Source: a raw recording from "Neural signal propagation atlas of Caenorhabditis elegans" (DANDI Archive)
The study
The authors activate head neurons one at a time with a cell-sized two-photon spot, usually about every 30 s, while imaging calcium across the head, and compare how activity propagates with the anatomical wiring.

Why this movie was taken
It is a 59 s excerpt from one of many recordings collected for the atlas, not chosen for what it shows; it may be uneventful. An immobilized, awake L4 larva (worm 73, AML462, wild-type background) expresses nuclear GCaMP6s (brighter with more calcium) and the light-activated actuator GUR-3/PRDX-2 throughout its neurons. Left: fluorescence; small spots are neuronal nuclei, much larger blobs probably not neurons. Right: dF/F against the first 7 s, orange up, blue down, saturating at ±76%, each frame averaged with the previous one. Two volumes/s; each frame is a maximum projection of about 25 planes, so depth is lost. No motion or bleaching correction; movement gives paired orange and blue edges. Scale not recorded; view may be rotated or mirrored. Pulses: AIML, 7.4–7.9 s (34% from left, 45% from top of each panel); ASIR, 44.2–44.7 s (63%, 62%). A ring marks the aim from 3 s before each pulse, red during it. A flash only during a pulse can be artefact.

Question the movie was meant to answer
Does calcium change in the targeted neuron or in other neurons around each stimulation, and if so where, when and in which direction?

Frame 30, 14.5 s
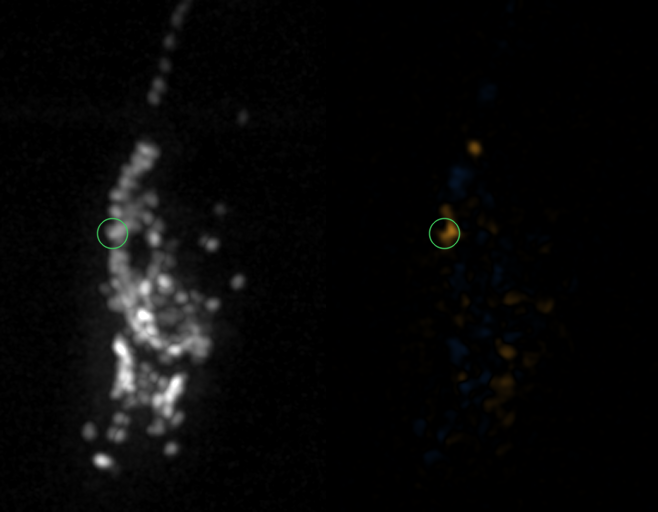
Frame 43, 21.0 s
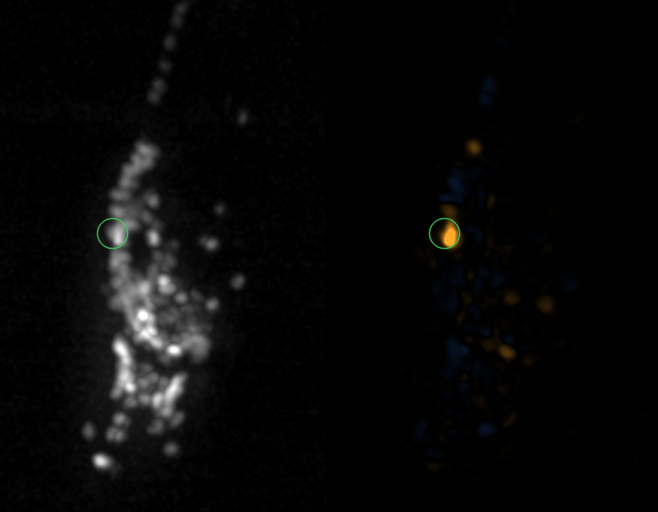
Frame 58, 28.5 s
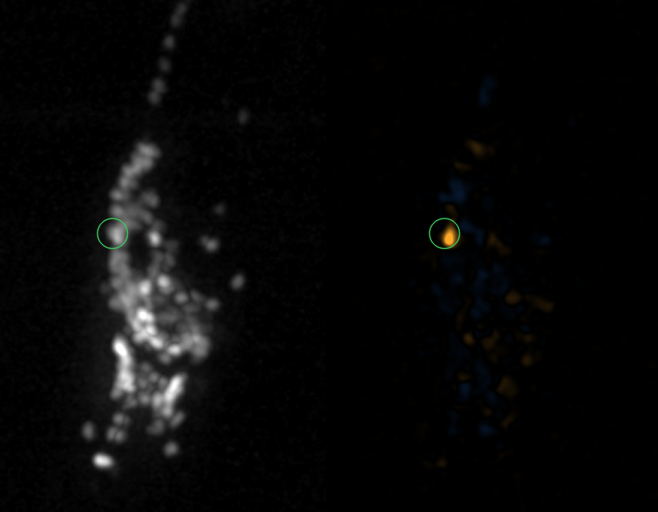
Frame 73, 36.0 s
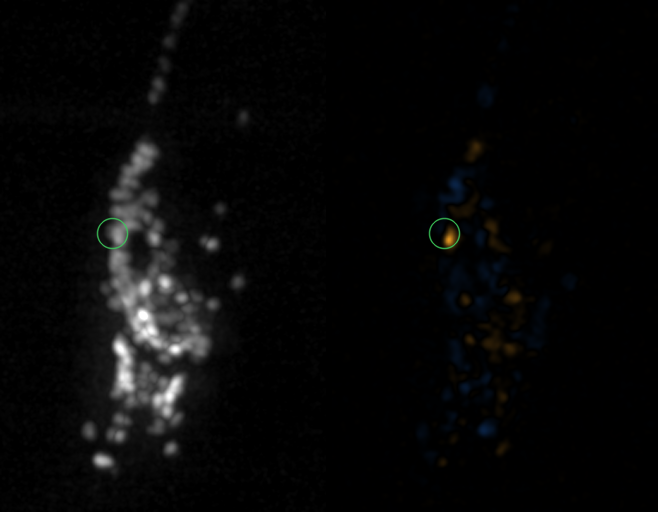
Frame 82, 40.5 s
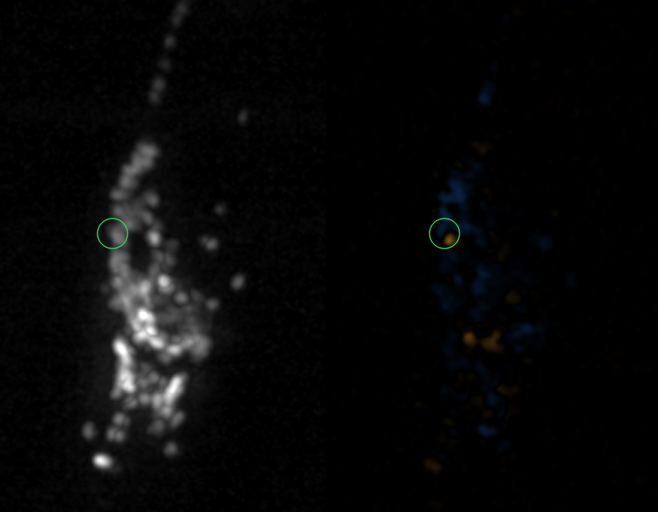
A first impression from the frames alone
The same five neurons become active twice, after pulses to two different targets, and more strongly the second time. Seen: five nuclei rise together from about 14 s, reach about 30-50% near 16.5 s and partly fade. The same positions brighten again from 46.5-50 s to larger amplitudes. They rise as whole nuclei without sideways movement. Inference: they may be an assembly with its own shared drive that either input can trigger, or one that fires on its own schedule. The stronger second event could mean priming by the first, a stronger input from ASIR, or chance. If the group is intrinsic, much apparent propagation in single trials would be re-ignition of a standing ensemble, not target-specific signalling.

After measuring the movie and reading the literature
Five worm neurons brighten together twice
In one immobilized worm, the same five nerve-cell positions brightened together twice, seconds after light pulses aimed at two different neurons, and three of the five clearly brightened more the second time; one minute of film cannot show whether the pulses caused this.

The tests that would settle the cause could not be run: sham pulses, long unstimulated stretches, depth tracking and this worm's other trials. The one available test of a standing assembly did not support it. Slow activity of the five at rest was no more correlated than random sets of five (p 0.08-0.34), though the windows are short.

What is seen is narrower and solid. Five of five named positions brighten together about 6 s after the pulse aimed at AIML, fade at least partly, and brighten again 2-5 s after the pulse aimed at ASIR. Across 82 nuclei outside the AIML aim, 8 rose in the first event, 9 in the second and 5 in both, against about 0.9 expected by chance. Peaks coincide within 0.7 px. Three of the five rose clearly more the second time; the other two did not differ beyond noise.

The second event is not a replay. The spot at ASIR's aim was silent in the first event; the recurring edge nucleus is its neighbour. At least two nuclei joined mainly or only in the second, the three strongest first-event risers did not return, 11 of 82 nuclei fell, and recruitment was staggered. Outside the five positions the two maps correlate only at 0.23, against 0.50 with them.

Processing is unlikely to have made this. The rises are in raw fluorescence, drift is below 0.8 px, and they survive removal of focus jitter, which these nuclei do share. Placebo windows in the same movie gave negative map correlations, and five other movies gave -0.12 to 0.09, though they are other worms and targets. The maximum projection could hide stacked cells. The excerpt could make a group that fires often look tied to the pulses.

Cause is inference. Frame by frame, the shared pattern is flat before the first pulse and from 30 to 41 s, and first rises after each pulse. That slightly favours recruitment by the pulses, but two events cannot exclude coincidence. For the edge nucleus, spill from the nearby ASIR target may add to the second rise. Whether the larger response reflects history, a stronger input or state is untested.

Spontaneous co-activation of subsets of worm head neurons is already published (PMC10942262), and the source paper attributes trial variability to state and history and tests against unstimulated recordings. What is left as new is one instance in one animal. I score it as a known kind, worth checking in the full recording.

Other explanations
1) Spontaneous state events that happened to follow the pulses, about 35%. For: latencies of seconds, falls of >0.15 in 11 of 82 nuclei in event 2, known irregular co-activation of groups of worm head neurons (PMC10942262). Against: no full event at 30-44 s.
2) Event 2 partly direct off-target excitation of A, about 10% as main cause. For: A is about 13 display px from the aim and rises with the aim spot at 46.5 s. Against: cannot explain event 1 (A is about 124 px from the AIML aim) or B-E1; the paper validated spot confinement.
3) Focus or motion artefact, about 7%. For: the five share fast jitter (r about 0.6 before any pulse), and jitter loading correlates with the event-1 rise over nuclei (0.5). Against: survives regression; equally strong loaders such as (244,211) and (224,129) change by 0.05-0.07.
4) Different neurons stacked in depth, about 8%. For: maximum projection. Against: five centroids within 0.7 px.
5) Priming or a stronger ASIR input as cause of the larger rises in A, C, E1: untested, one trial each. Residual signal does not account for these three, which had returned to baseline.

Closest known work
Nearest: PMC10942262 (opened, passages): groups of C. elegans head neurons activate together spontaneously and irregularly, with recurring motifs. Same: recurrent co-activation of a subset. Different: no targeted pulses, identified cells. PMC10632145 (opened, passages; source): same preparation, trial variability attributed to state and history; different: pairwise, not this group. PMC13661047 (opened, passages): sensory and motor clusters under bacterial stimuli, motor clusters peaking tens of seconds later; different stimulus. PMC11228852 (opened, passages): the TWISP strains; no such group in what I read. PMC6894930 (abstract only): AIA response reliability depends on sensory state. LEFT AS NEW: only the single-worm instance, 5 positions after two different targets.

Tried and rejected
DF/F display: rejected, events are in raw left-panel intensity. The two-frame averaging of the right panel can blur timing by about 0.5 s but was not used for measurement. Lateral motion: below 0.8 px. Focus jitter: present, insufficient. Maximum projection: could merge stacked cells; cannot be excluded. The 59 s excerpt: limits us to two events and hides the group's base rate; it could make a frequently active group look pulse-linked. Resting coherence as proof of an assembly: raw r 0.36 exceeded random sets (95% 0.26) but was fast shared jitter; the slow part did not. 'Larger in all five': rejected for B and D. An exact replay: rejected. Third event at 24-26 s: small shoulders on the decay, not separable. Naming the five: not possible.

